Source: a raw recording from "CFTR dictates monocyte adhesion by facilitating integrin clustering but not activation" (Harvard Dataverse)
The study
The authors examine how CFTR, the channel mutated in cystic fibrosis, relates to monocyte adhesion and to integrins, the cells' adhesion receptors. Flow-chamber recordings were made on three days, with or without the chemokine CCL2 and with 0, 10 or 50 µM CFTR inhibitor.

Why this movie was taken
It is one of many fields recorded to compare these conditions. Here there is 10 µM inhibitor (compound and timing not recorded) and no CCL2 (inferred from the folder label). Monocyte source is not recorded for this assay. The paper describes a chamber coated with P-selectin and ICAM-1. Single panel, greyscale transmitted light with DIC-like relief; nothing is fluorescently labelled, so integrins cannot be seen. Dark bands at top and bottom appear to be channel walls. Flow runs right to left (inferred from motion). 512 x 512 px, about 0.97 µm per pixel (inferred); 30 raw frames, 0.1 s apart (inferred), 0 to 2.9 s, without registration or shading correction. Shear stress and time since flow began are unknown. Cell density differs between fields. 'Adherence' names the assay, not each cell's behaviour; the clip is short and may be uneventful.

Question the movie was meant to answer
How do monocytes given this inhibitor dose without CCL2 behave on the coated surface under flow?

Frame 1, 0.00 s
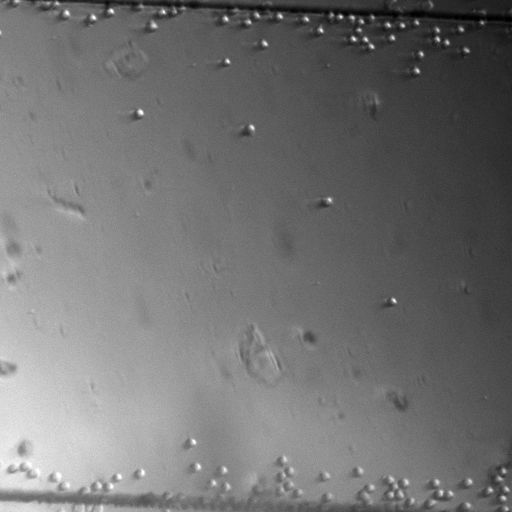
Monocytes are being tested for their ability to leave flowing fluid and hold onto an imitation of inflamed vessel wall. In leukocyte adhesion generally, PSGL-1 on the cell forms brief bonds with P-selectin, which slow the cell into rolling. Chemokine signals such as CCL2 acting through CCR2 then shift β2 integrins to a high-affinity state that grips ICAM-1 and stops the cell. Without added CCL2, this field probes how well the cells hold using selectin bonds and whatever integrin activity they already have, with CFTR partly or fully inhibited; it needs comparison with the other doses to reveal any inhibitor effect.

At this moment the monocytes are compact and round, roughly 10 µm across, with none clearly flattened or extending a leading edge, so there is no sign of the spreading that follows firm arrest. They crowd along both channel walls, some in small clusters, while only a few sit in mid-channel. Fluid moves slower beside side walls, so lower drag there probably lets weak bonds survive, although uneven coating or cell delivery could give the same pattern. Position alone cannot separate rolling, arrested and merely settled cells; their displacement over the coming frames will.

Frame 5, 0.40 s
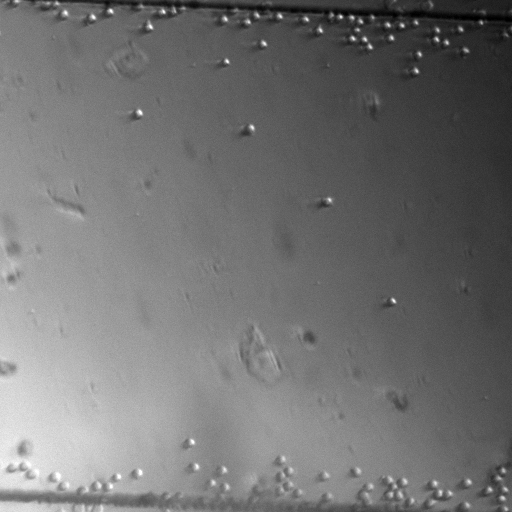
The monocytes are splitting into slow movers and cells that hold. Several near both walls creep downstream about 1 to 2.5 µm in 0.4 s, roughly 3 to 6 µm/s and a quarter of a cell diameter at most, while staying round. Close neighbours, including some in the same small cluster, stay put, as do marks fixed to the chamber. Such slow travel fits rolling, with P-selectin bonds probably breaking at the rear as new ones form in front. Rotation cannot be resolved, however, and with shear unknown, some cells could simply be tumbling along the surface. One more monocyte enters the field from upstream along the upper wall, already moving slowly at the surface, so the attached population is still being supplied.

Two of the four mid-channel monocytes do not move, although flow away from the side walls should be at least as strong. They are probably held by stronger bonds, perhaps integrin–ICAM-1, so wall shelter alone does not explain holding. The other two creep about 0.5 to 1 µm. Neighbours behaving differently under similar drag suggests that bond number or integrin activity varies between cells, or that the coating is patchy. A pause between rolling steps could still pass for arrest over this interval.

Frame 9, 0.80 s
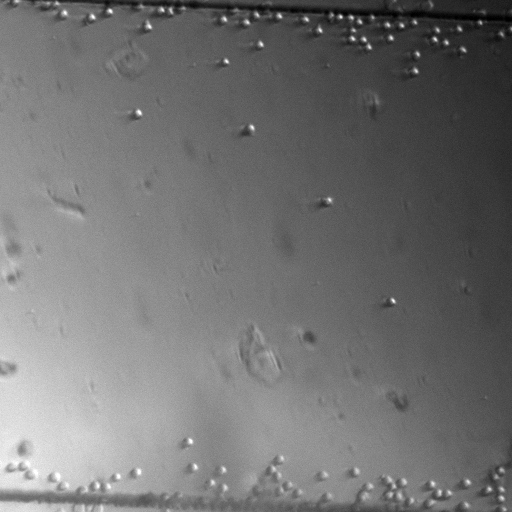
One monocyte in the small cluster beside the lower wall breaks from its slow creep: it skips about 16 µm downstream between 0.5 and 0.7 s, smeared by its own motion at 0.6 s, then settles against its neighbours. That is roughly 80 µm/s, well over ten times the pace of other creeping cells. The cell beside it slips only about 3 to 4 µm as the skipper passes. The two cross so closely that an exchange of identity cannot be wholly excluded. A brief loss of P-selectin tethers followed by recapture would explain this jump and stall, as could contact with the neighbouring cells catching it.

Elsewhere the same two behaviours persist. Most creeping monocytes near the walls advance only 0.5 to 2 µm, and a few reach 3 to 4 µm. Two mid-channel cells have kept their places for 0.8 s, while the one furthest downstream has crept nearly 2 µm in all and the one furthest upstream about 1 µm. The two still cells strengthen the case for stable holding without added CCL2, but cannot show whether integrins or many selectin bonds provide it.

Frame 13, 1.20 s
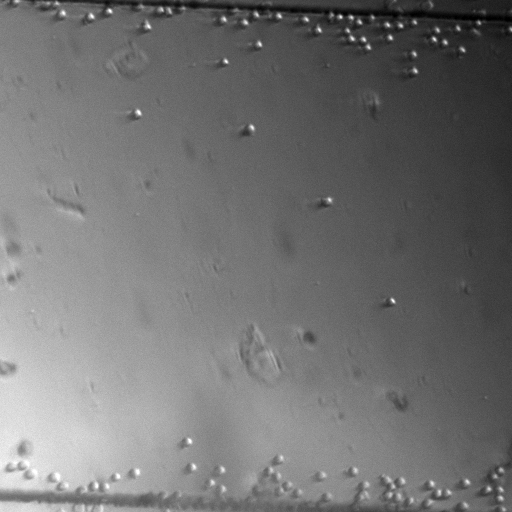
A monocyte that came in from upstream along the upper wall now loses its grip and regains it. Between 1.0 and 1.2 s it leaps about 24 µm downstream, near 120 µm/s and smeared by its own motion, and comes up just behind cells already attached there. A failure of its last few P-selectin tethers followed by recapture would produce this, with the slower flow beside the wall or contact with attached cells possibly helping the catch.

The other monocytes are still mostly creeping, as if bonds at the surface keep breaking and re-forming under drag. Most movers along both walls advance about 0.5 to 1.5 µm in 0.4 s (roughly 1 to 4 µm/s). One near the lower wall makes 3 to 3.5 µm, and one in an upper-wall group slides nearly 6 µm past its neighbours. Marks fixed to the chamber stay put, so this is true cell motion. In one small wall-side cluster a cell edges forward while its immediate neighbour holds, again pointing to cell-by-cell or patch-by-patch differences in grip.

Two mid-channel monocytes remain in place. The one furthest downstream has now crept more than 2 µm in total and may be rolling very slowly on many P-selectin bonds rather than locked by integrins. No cell visibly flattens.

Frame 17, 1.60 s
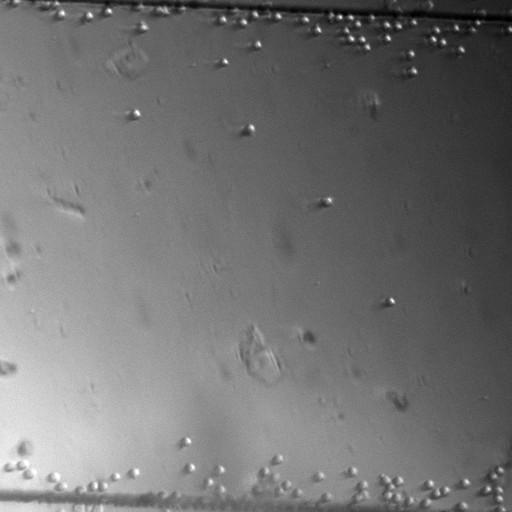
The monocytes keep sorting into slow rollers and holders, and most tethers are surviving the drag. The cell that leapt along the upper wall has been recaptured: after 1.3 s it creeps only about 1 µm, so its bonds to the surface have re-formed within a few tenths of a second. The mid-channel cell furthest downstream slips about another 1.2 µm (roughly 3 µm/s), which fits slow rolling. Two other mid-channel cells have now held their place for 1.6 s, consistent with firm arrest, though a dense set of selectin bonds could hold as long.

In the lower wall cluster, one monocyte moves about 4 µm downstream, near 10 µm/s, while the cell just beside it shifts by only 1 to 2 µm, most of it in the last 0.1 s. Its advance is spread over several frames rather than a single jump, as expected if bonds break and re-form in quick succession. At the end of the interval, one cell beside the upper wall begins to lurch toward its downstream neighbour. Most other wall cells creep 1.5 µm or less. This mixed grip could come from uneven integrin activity, ligand number or coating; this single dose cannot assign it to CFTR. No monocyte visibly spreads.

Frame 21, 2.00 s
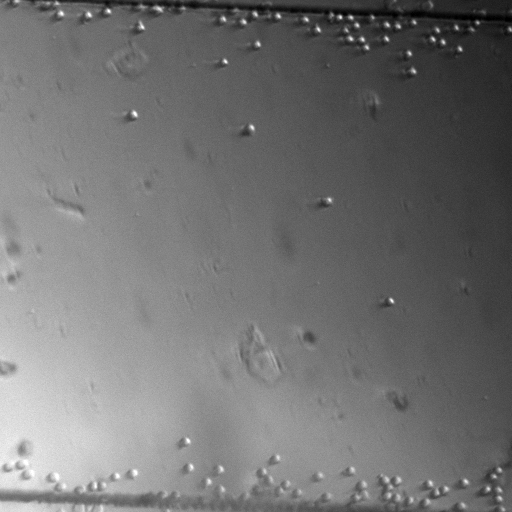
The monocytes mostly stay in slow rolling or holding, but some grips fail briefly. Beside the upper wall, one cell finishes a lurch of roughly 9 µm and comes to rest overlapping its downstream neighbour. In the lower-wall cluster, a cell that had nearly stalled slips about 6 µm, more than half of it by 1.7 s, and ends among its neighbours. The timing differs from cell to cell and the typical creep does not change, so a surge of flow is unlikely; local bond failure and recapture fit better. No attached cell is clearly washed away.

A pair near the upper wall shows unequal grip: the cell nearer the wall advances about 2.5 µm (roughly 6 µm/s), while its neighbour slightly farther into the channel, where drag should be no weaker, creeps only about 1 µm. Local shelter therefore cannot explain this pair; bond number, integrin activity or patchy ligand probably differs.

The mid-channel monocyte furthest downstream speeds up, slipping about 2.7 µm (near 7 µm/s). Its repeated advances fit slow rolling better than firm arrest, probably because P-selectin bonds turn over without integrins locking the cell. Two other mid-channel cells have held for 2.0 s. Most wall cells creep 1.5 µm or less, and none visibly spreads. This says nothing yet about the inhibitor's effect.

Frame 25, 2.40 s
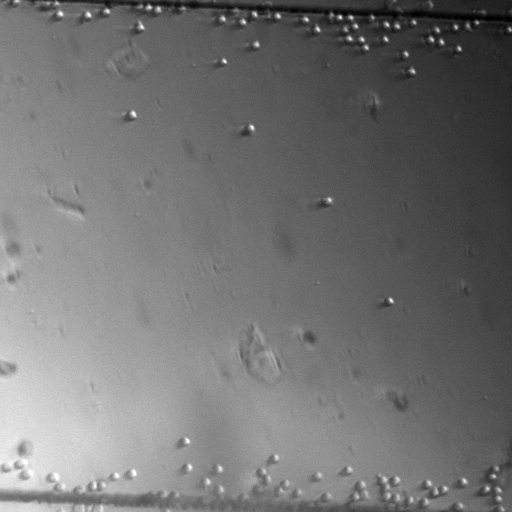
The monocytes are mostly keeping their individual behaviours: the fast creepers stay fast and the holders still hold, with slower creepers between them, so grip looks graded rather than all-or-none. In the pair near the upper wall, the cell nearer the wall advances another 3 µm or so (about 7 µm/s) while its neighbour creeps about 0.8 µm. The mid-channel cell furthest downstream slows, slipping only about 1.2 µm. Two other mid-channel cells have now held for 2.4 s to within a few tenths of a µm, and one cell beside the upper wall holds just as tightly although a cell touching distance away rolls past several µm. This favours integrin–ICAM-1 arrest over sparse selectin bonds, though it does not prove it. Patchy coating also remains possible, since most rollers have covered less than a cell diameter.

The monocyte recaptured beside the upper wall swings toward the wall between about 2.3 and 2.4 s, moving some 5 µm into the gap between two attached cells. Breakage of one tether while another holds, or contact with those cells, could turn it this way. No cell clearly detaches or spreads.

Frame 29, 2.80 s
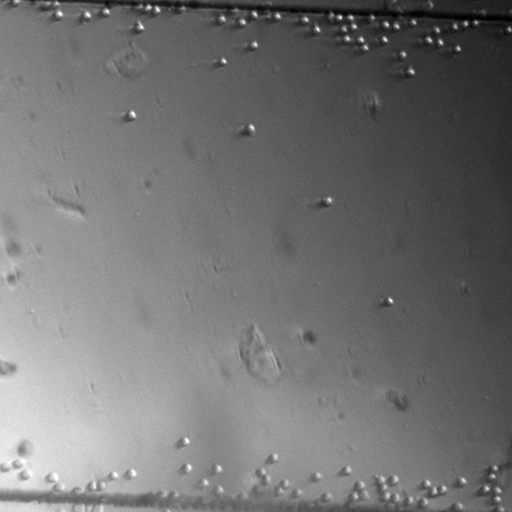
The monocytes near the end of the clip (0.1 s of recording remains) behave much as they began: selectin-type rolling dominates beside the walls, while a minority hold. Near the upper wall, one cell advances about 2.5 µm (roughly 6 µm/s) while its slower neighbour creeps about 1 µm. Along the lower wall, most movers advance 0.5 to 1.5 µm between neighbours that hold, and two in one cluster reach more than 2 µm. The monocyte that swung toward the upper wall settles between two attached cells and creeps only about 1 to 2 µm. With no clear skip or detachment in this interval, bond turnover seems to be keeping pace with drag.

Among mid-channel monocytes, two still hold after 2.8 s, the best candidates for integrin arrest. The furthest-downstream cell slips only about 0.6 µm, so its slow roll may be pausing. The furthest-upstream one has crept a little in every interval, about 0.5 µm in this one and over 3 µm in all, at a steady rate near 1 µm/s. That is too slow for the typical roller here and too mobile for firm arrest.

Nothing visibly spreads, but 2.8 s is short for spreading. At this dose without CCL2, cells can roll and some can hold; whether CFTR inhibition shifts that balance needs the untreated and CCL2 fields.

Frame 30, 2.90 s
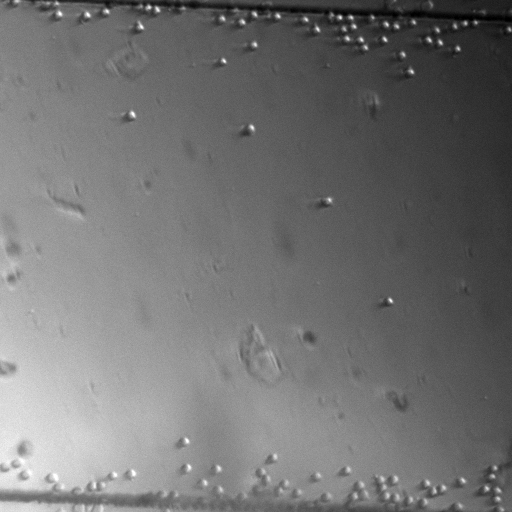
The monocytes' adhesion does not visibly change over this last 0.1 s: the attached cells keep their places, with no clear skip, release, capture or spreading. A cell rolling at 1 to 6 µm/s should travel only about 0.1 to 0.6 µm in that time, so the apparent stillness cannot be read as arrest. One possible exception is the small group at the downstream end of the lower wall, where one or two cells seem to edge about 1 µm downstream while a nearby fixed mark stays put. That would suit one short rolling step as a few selectin bonds fail and others take the load, but it is close to the limit of measurement.

Over the whole clip, most tethers survive the drag without added CCL2, probably through selectin bonds, with integrin–ICAM-1 arrest a plausible but unproven reason that a few cells hold.  This field alone cannot show what the inhibitor changes.

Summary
Monocytes flowing over this surface are held against drag by bonds on their undersides. In leukocytes generally, short-lived PSGL-1–P-selectin bonds allow rolling, and activated integrins binding ICAM-1 slow and stop the cell. From 0 to 2.9 s most monocytes that could be followed crept downstream while staying round, typically 3 to 10 µm in total (about 1 to 3.5 µm/s; the fastest steady roller covered 18 µm), as expected if bonds break and re-form. Two mid-channel cells, at least five beside the upper wall and two or three near the lower wall moved no more than about 1 µm.

A few grips failed briefly. One cell in a lower-wall cluster skipped about 16 µm between 0.5 and 0.7 s. Another entered from upstream along the upper wall, leapt about 24 µm between 1.0 and 1.2 s, was caught, and settled between attached cells. Smaller lurches of 6 to 9 µm came between about 1.5 and 2.0 s. Speeds grade from rolling to holding. I saw no clear spreading and no washout of an attached cell; whether the arriving cell came from the free stream or was already rolling cannot be seen.

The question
Without added CCL2 at this inhibitor dose, monocytes mostly roll slowly on the coated surface, and a minority hold for the whole clip. The movie answers the question partly. Comparing 0.00, 0.80, 1.60, 2.40 and 2.90 s shows both behaviours: the same wall-side cells advance step by step while two mid-channel cells stay put. The 0.50 and 0.70 s frames bracket one skip, and 1.00 and 1.20 s the other.

The field cannot show whether selectins or integrins carry each cell, because neither is labelled. It also cannot show what the inhibitor does. In single fields of the same day, cells without CCL2 or inhibitor crept at a similar pace (median about 6 µm in 2.9 s), while with CCL2 at this same dose most cells moved under 1 µm. That fits chemokine-driven arrest and offers no sign that 10 µM stops rolling, but one field each is not a test; replicate fields and the 50 µM dose are needed. Holding for 2.9 s is short evidence for firm arrest, and shear is unknown.

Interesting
1. Some monocytes creep at only 1 to 2 µm/s, between the faster rollers and the holders. The furthest-downstream mid-channel cell crept near 2 µm/s at first, sped up to about 7 µm/s between 1.6 and 2.0 s, then slowed. Partly activated integrins could be braking these cells, or selectin bonds could simply be numerous. In neutrophils, P-selectin binding can activate nearby β2 integrins within a second without chemokine [PMC9692129], so braking without CCL2 is possible. I am confident of the motion, not the cause. Longer tracking with β2-integrin blockade, or surfaces lacking ICAM-1, would test this.

2. Skipping monocytes slowed beside attached neighbours, at both walls. Bound cells may help catch a slipping one, by contact or by altering local flow. Confidence is low, because there are few skips and crowding puts neighbours almost everywhere near the walls. Labelled cells at low and high density, with PSGL-1 blocked to prevent leukocyte–leukocyte tethering, would test it.

3. Monocytes are far denser along both side walls. Lower shear there may favour capture, but delivery or coating could do the same. The pattern is certain here, its cause is not; a field without inhibitor from the same day has cells across the whole channel, so it is not a fixed feature of the chamber. Imaging labelled ligand, measuring flow with beads and using a wider channel would separate these, and would show whether wall cells bias adhesion counts.

